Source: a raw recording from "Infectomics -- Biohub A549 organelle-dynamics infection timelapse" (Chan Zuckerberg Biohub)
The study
The archive collects 3D timelapses of live A549 human lung adenocarcinoma cells carrying a fluorescent organelle reporter, taken on Mantis, a combined label-free and light-sheet microscope. With this marker it lists uninfected control (12 fields), dengue virus at MOI 5 (12 fields) and Zika virus at MOI 5 (6 fields).

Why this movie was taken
It is one of the Zika fields (MOI 5, well C2), recorded as part of a systematic collection and not chosen for what it shows. Top panel: fluorescence, green = SEC61B (endoplasmic reticulum). Bottom panel: label-free phase of the same field, a single plane. A viral sensor (magenta) is listed, but this well shows only background in it, so no channel reports which cells are infected. 50 frames, 30 min apart, from 4 h to 28.5 h after infection, taking the archive's 'hours post perturbation' as the first frame; 0.170 µm per pixel. Fluorescence is a projection that may not span the full cell depth, shown at fixed contrast with gamma 0.7; the brightest parts can saturate. Bleaching, drift and focus are not corrected. Fields of one well may overlap.

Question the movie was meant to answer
Do the ER signal and the shape of cells exposed to Zika virus change over this period, and if so how and when?

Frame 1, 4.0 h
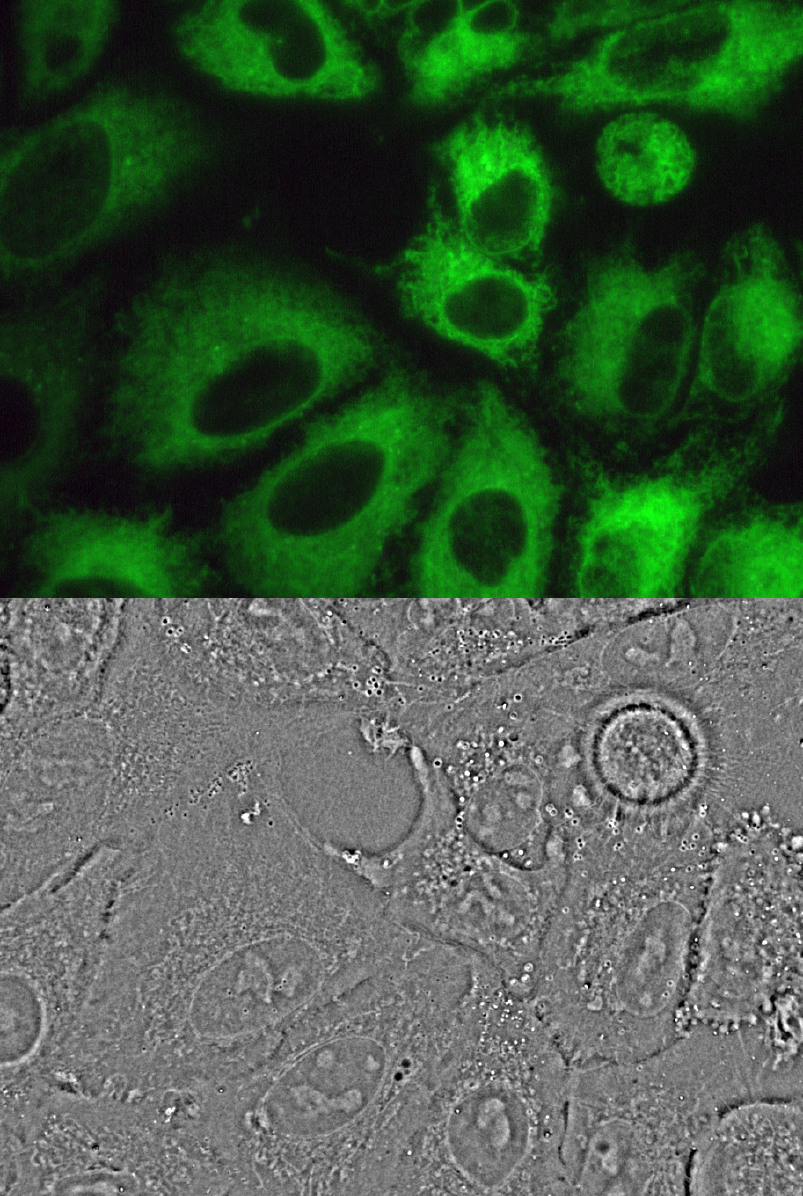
These A549 lung epithelial cells carry a reporter for SEC61B, a subunit of the channel that passes new proteins into the ER, so the signal maps a membrane system that runs from the nuclear envelope out through dense perinuclear sheets to peripheral tubules. Zika virus depends on this organelle: in other work its RNA is translated there as a polyprotein, and viral proteins then bend the membrane into replication vesicles and draw ER toward the nucleus, sometimes ending in vacuolation and death. The movie asks whether such remodelling appears, and when.

At 4 h, when virus is typically only entering and beginning translation, the ER looks ordinary. Most cells are flat and spread, with SEC61B ringing smooth oval nuclei, thickest beside them and fraying into a fine network at the edges; nucleoli are distinct in phase. Brightness varies between cells, probably from reporter expression and cell thickness. Two small, adjacent cells have brighter, coarser ER and many phase-dense granules, which could be stress or normal variation. One cell has rounded up, with fine fibres radiating from its edge and ER filling a sphere with dark gaps; it is probably in mitosis, though detachment is possible. Nothing here identifies infected cells.

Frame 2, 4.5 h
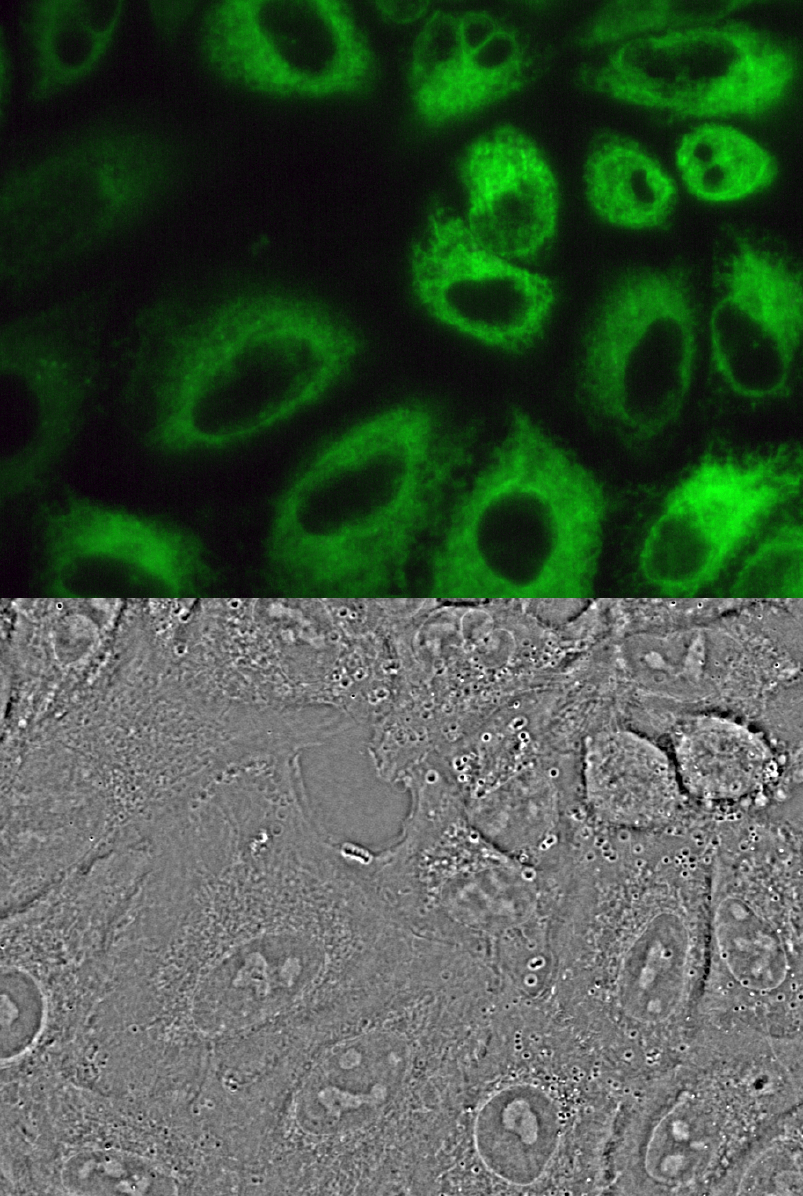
The rounded cell has divided, which settles the earlier doubt: it was in mitosis, and the fibres around it were probably retraction fibres left where its edge had been anchored. Two small daughters now sit side by side, still compact and rough-surfaced in phase, so chromosome separation and most or all of cytokinesis fit within 30 minutes. Each daughter inherited abundant SEC61B-labelled ER. It surrounds small dark spaces, one in one daughter and two in the other, which are probably chromatin masses or lobes of nuclei whose envelopes, themselves made from ER, are re-forming. At least this cell could finish division at 4.5 h, though whether it carries virus is unknown.

Neighbouring cells have advanced into the bare gap in the monolayer, narrowing it. Elsewhere the ER keeps its perinuclear and reticular layout. Blurred nuclear outlines in a few cells probably reflect a focus shift, so no Zika-like remodelling is evident.

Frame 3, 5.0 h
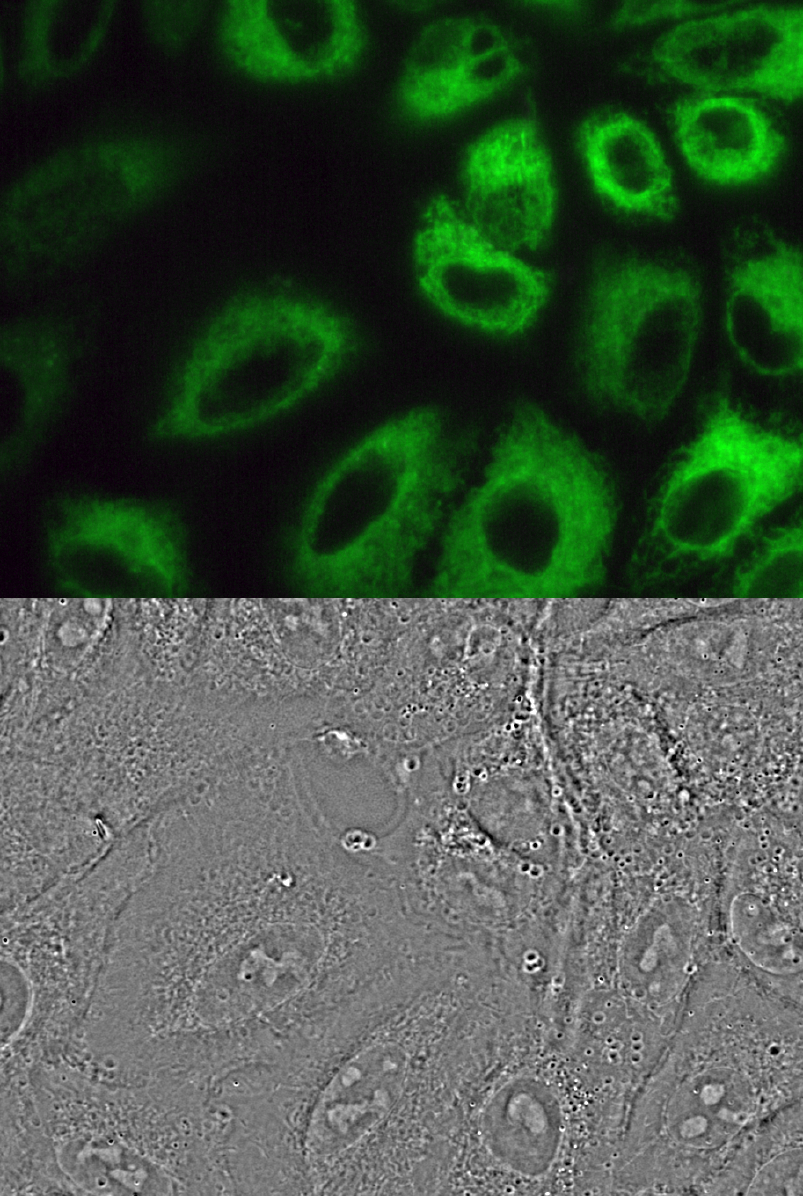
The daughter cells are leaving mitosis and returning to interphase form. Where each had one or two small dark spaces within its ER, each now has a single, much larger nuclear space with a thick SEC61B collar. Their nuclei have probably swollen as chromatin decondensed and protein import resumed through the re-formed envelope. The two spaces in one daughter may have been lobes that merged, and ER still indents that nucleus. Both cells have lost their sharp, rounded phase outlines, so they are flattening and re-adhering. Their brighter ER is therefore more likely compaction around the nucleus during this re-spreading than viral remodelling.

Neighbouring cells have closed the bare gap a little further. The two small granular cells keep their dense, reticular ER without clear progression. One cell above them has rounded dark compartments in its ER, already present at 4.5 h; these could be nuclear lobes or vacuoles. Other cells look unchanged, so no Zika effect is apparent by 5 h.

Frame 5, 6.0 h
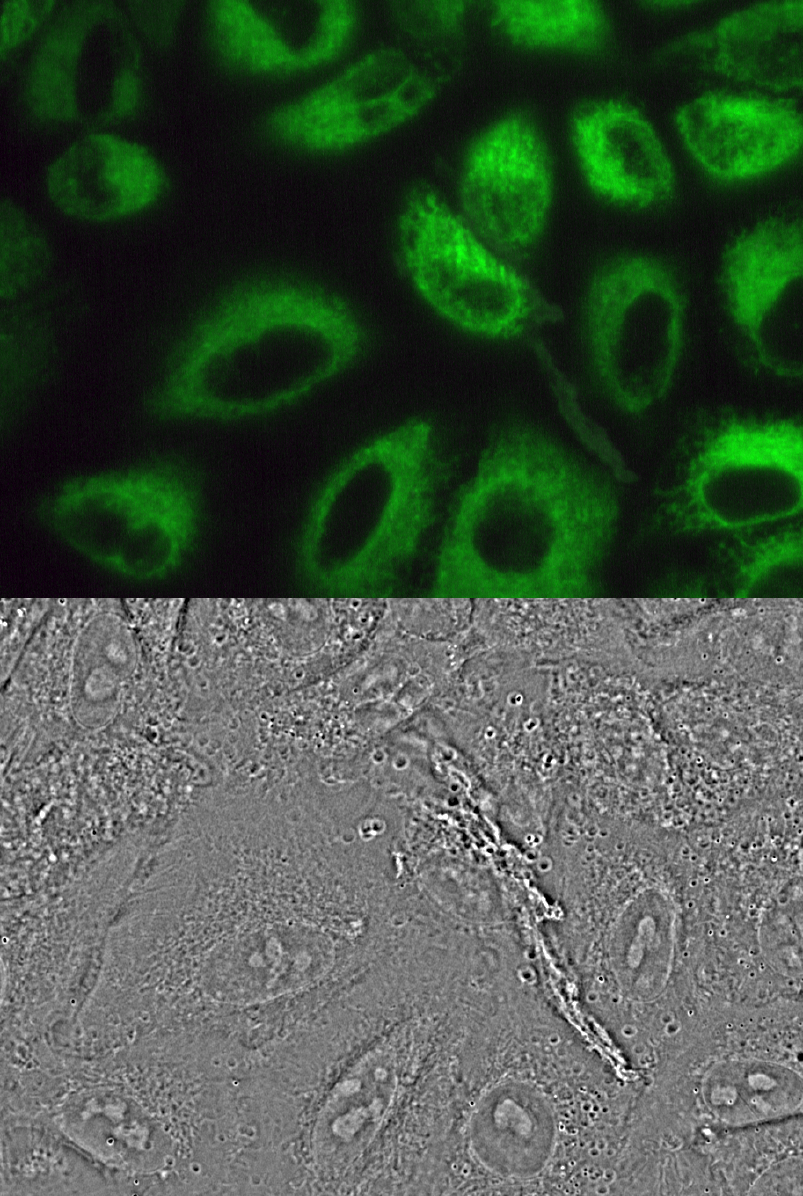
A second cell has probably gone through mitosis. The dim, flat cell at the left had rounded into a sphere by 5.5 h, with SEC61B-labelled ER excluded from its centre, probably by chromosomes and spindle. By 6 h the sphere is gone, replaced by a granular, re-spreading area containing a compact cell with a crescent of ER. This may be one daughter; a second is not clearly visible. Division continues in the culture, but neither cell's infection status is known.

Neighbours have sealed the small bare gap by spreading over it. The cell with dark ER-bounded compartments has elongated and moved, keeping them; nucleolus-like bodies there in phase make nuclear lobes likelier than vacuoles.

A rough strand now crosses the monolayer beside the granular pair. Its faint signal lacks an ER network, so it could be a folded cell margin or autofluorescent debris. ER streaks lie beside it in the lower cell, perhaps from mechanical distortion. Most other cells keep ordinary ER, so Zika remodelling is still not evident.

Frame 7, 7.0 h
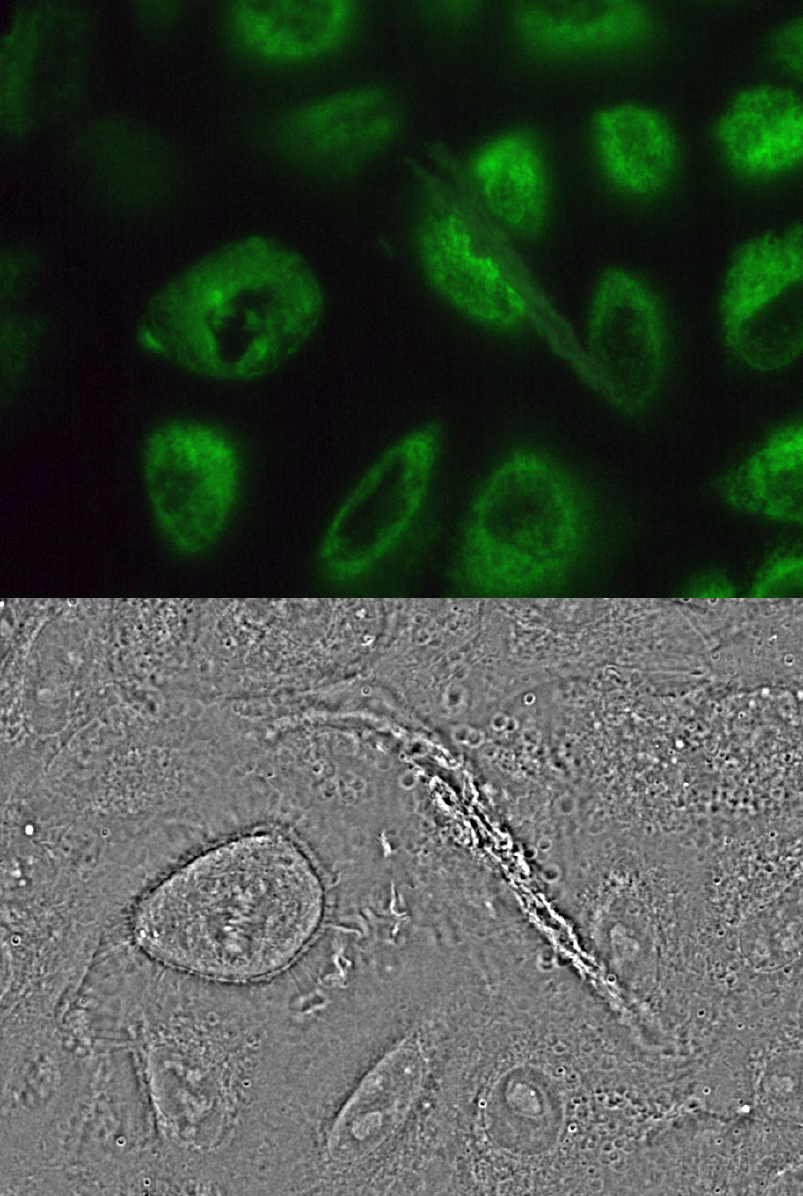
A third cell has entered mitosis, and quickly. The large flat cell left of the granular pair was still spread at 6.5 h, with ER around an intact oval nucleus. By 7 h it has rounded up inside a sharp phase edge, anchored by fine fibres that are probably retraction fibres. The smooth nuclear gap in its SEC61B signal is now a small, ragged dark space crossed by ER-positive strands, and its nucleoli have given way to coarse central texture. Nuclear envelope breakdown is the likely cause, with condensed chromosomes now excluding ER, probably in prometaphase or metaphase. Its infection status remains unknown.

Other cells appear to have lost their peripheral ER, but many blur or shrink together, which suggests a focal shift toward their tops rather than Zika-driven collapse. At this level the rough strand overlies the lower granular cell and reaches farther along the pair, so it probably rests on top of the monolayer, which favours debris or a raised fold. No Zika remodelling can be identified.

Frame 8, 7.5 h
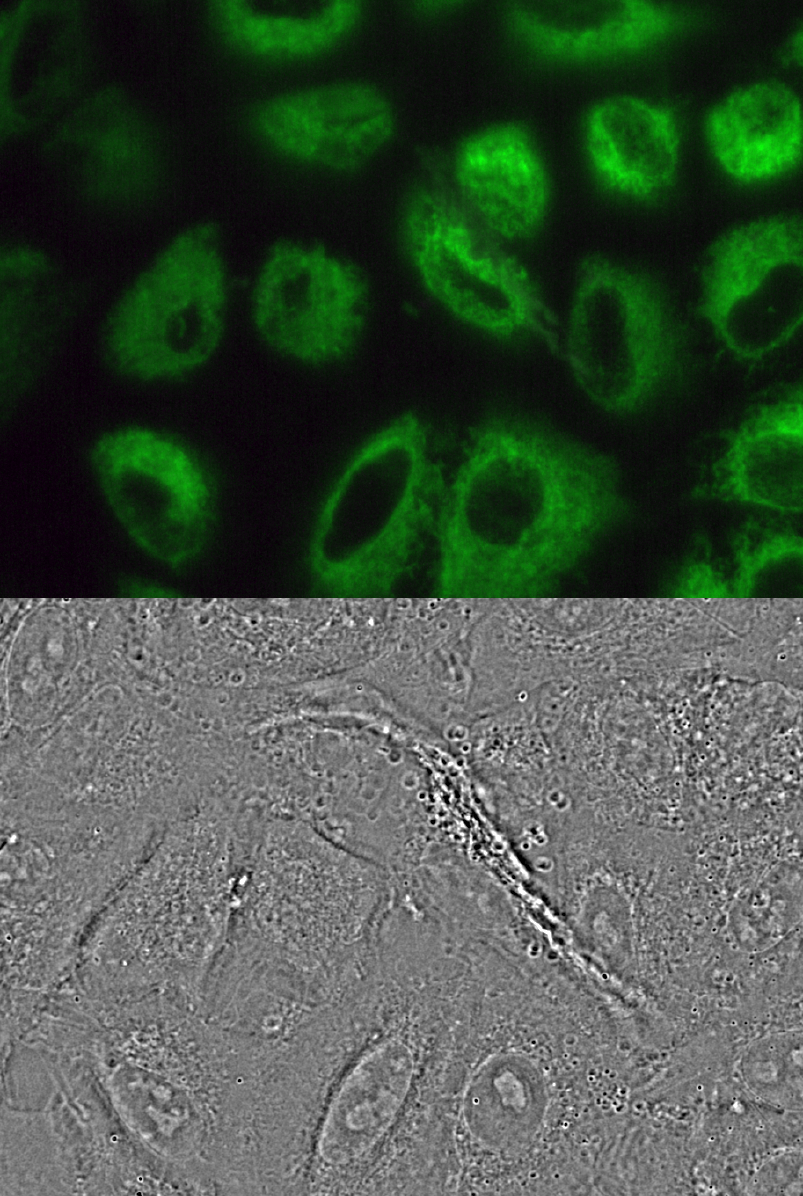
The third mitotic cell has divided, so it went from an intact nucleus at 6.5 h to two separate daughters at 7.5 h, within about an hour. SEC61B-labelled ER has been shared fairly evenly between them. Each has a small dark space in its ER, probably a re-forming nucleus still compact around its chromatin; a thin ER-positive strand inside one may be membrane folded into a lobed nucleus. Faint signal between the daughters, with phase-bright granules where they meet, could be a remnant of the intercellular bridge. Both have already lost the sharp rounded edge and are re-spreading.

In the other cells, the fine peripheral ER network and clear nuclear outlines are back, which supports a focal shift at 7 h over any real ER collapse. The lower granular cell now shows an elongated, ER-bounded nucleus beside the strand. By 7.5 h, division is still being completed and no Zika-like remodelling is evident, although infection status remains unknown.

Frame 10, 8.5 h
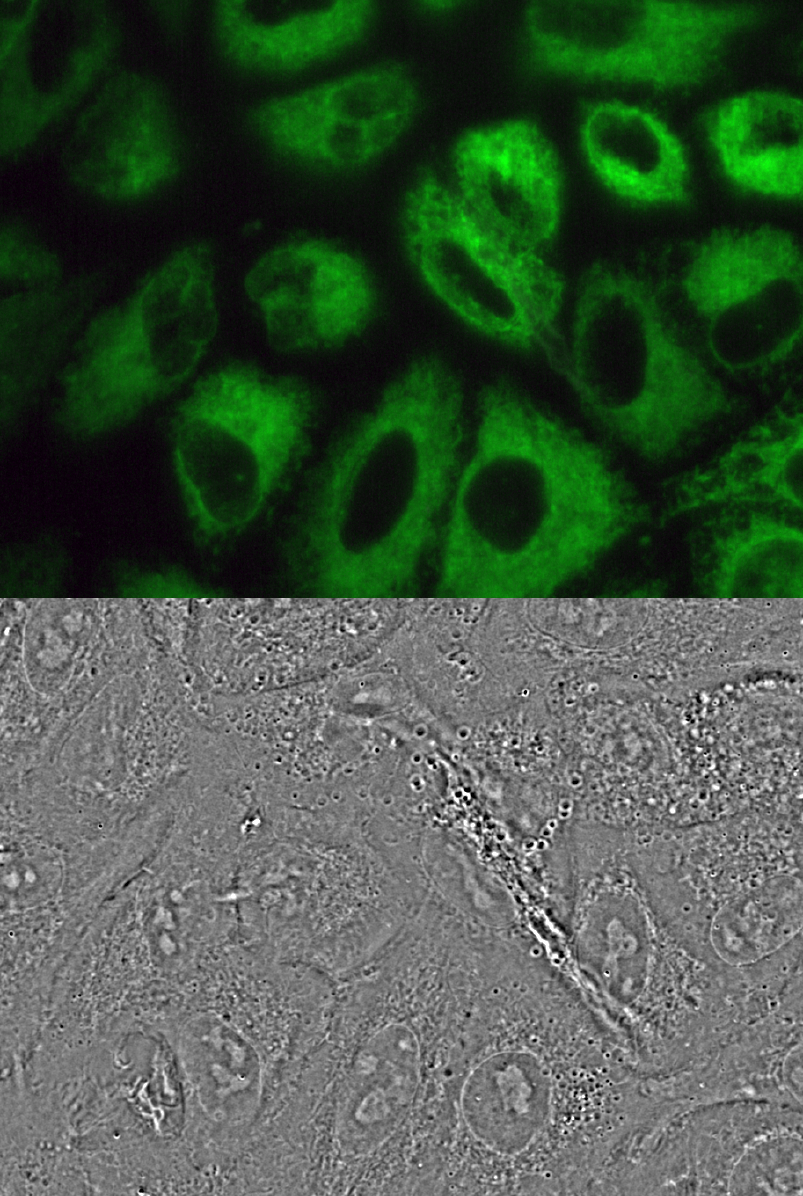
The two daughters of the third division are rebuilding interphase nuclei. Over this hour, each small dark space in their SEC61B signal has expanded into a large, dimmer region bounded by a thin ER rim, and nucleolus-like bodies have returned in phase. Chromatin has probably decondensed while protein import swelled the nuclei. ER strands still cross the left daughter's nuclear region and divide the right's into lobes, probably because membrane folds remain. The nuclei lie toward the sister cell, with most ER on the far side, so this one-sided ER looks like post-mitotic polarity rather than viral clustering. A bright phase line between them is probably an intercellular bridge remnant; abscission is unresolved.

The lower-left cell has shifted roughly 10 µm toward these daughters, keeping a smooth nucleus with ER massed on its leading side. ER septa still divide the neighbouring multilobed cell, again favouring nuclear lobes. Clearer nuclear gaps elsewhere may partly reflect focus. No distinct Zika-like remodelling is visible by 8.5 h.

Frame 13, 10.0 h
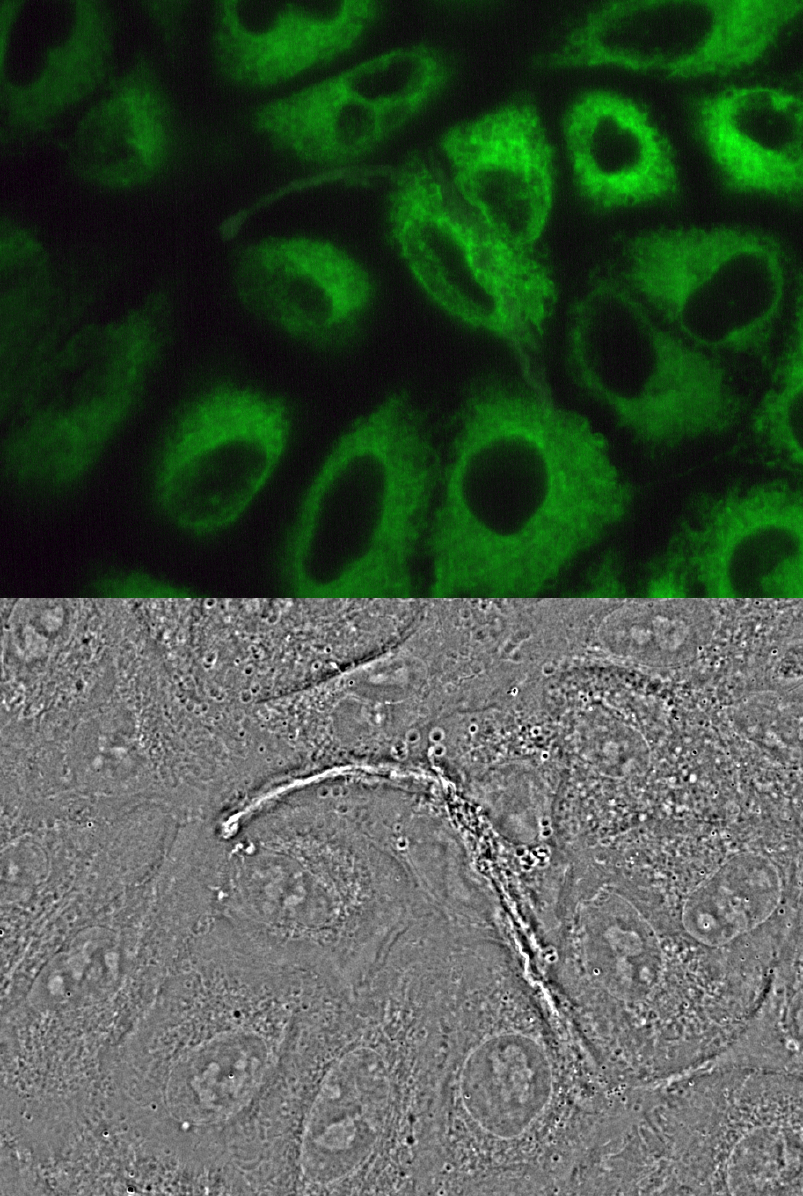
The sisters of the third division have now separated, and the movie probably catches their abscission. The bright bridge-like line between them is gone by 9.0 h, leaving a compact grain at the right daughter's edge that could be a midbody remnant. The left daughter then moves away by about a cell's width, while the right stays near the division site. The right daughter's nucleus loses most of its deep ER septum and becomes a more unified oval, with ER still massed on its outer side. Nuclear rounding therefore takes at least two hours after division.

The rough strand pivots across the granular pair, and by 10 h one end swings free into an arc with a swollen tip. That makes a raised cell margin unlikely: it is probably a loosely attached fibre or a dead-cell remnant. The lower granular cell's nucleus has narrowed beneath it, perhaps from pressure or focus.

The multilobed cell keeps its ER septa. Elsewhere, nuclear outlines vary between time points without a lasting trend, and no distinct Zika-like remodelling is evident.

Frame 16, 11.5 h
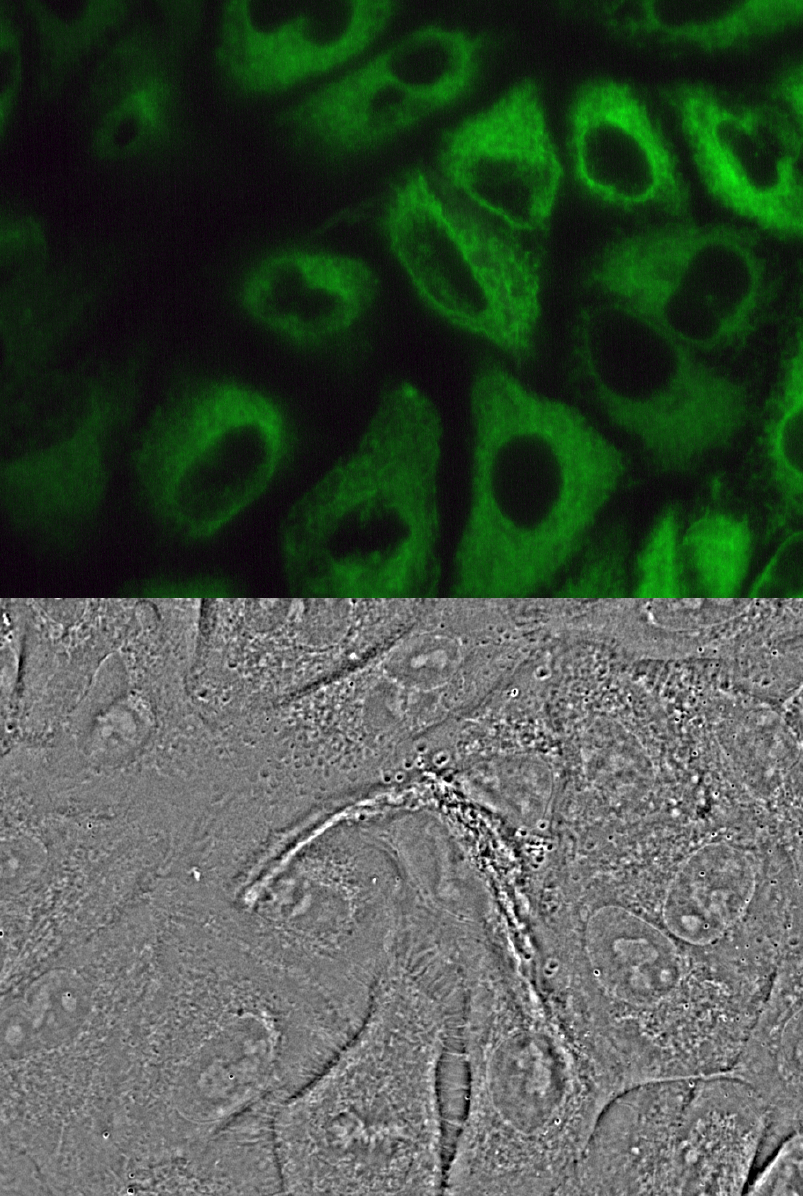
Cells are still dividing at 11.5 h, with one completed mitosis and another beginning. The cell at the lower right still had an interphase nucleus at 10.0 h. By 10.5 h it had rounded up, its SEC61B-labelled ER in thick curved layers around a small dark centre, and by 11.0 h two daughters had replaced it. They remain compact, so their bright, dense ER again fits post-mitotic compaction.

The cell at the bottom centre kept an oval, ER-bounded nucleus through 11.0 h. By 11.5 h the envelope outline has given way to a ragged dark band, matched in phase by a coarse bar that is probably condensed chromosomes congressing toward a metaphase plate. Its margins are retracting, opening gaps bridged by fine retraction fibres.

The right daughter of the third division again shows ER indenting its nucleus; either its earlier rounding was incomplete or focus hid the fold. No distinct Zika-like remodelling is evident, and infection status remains unknown.

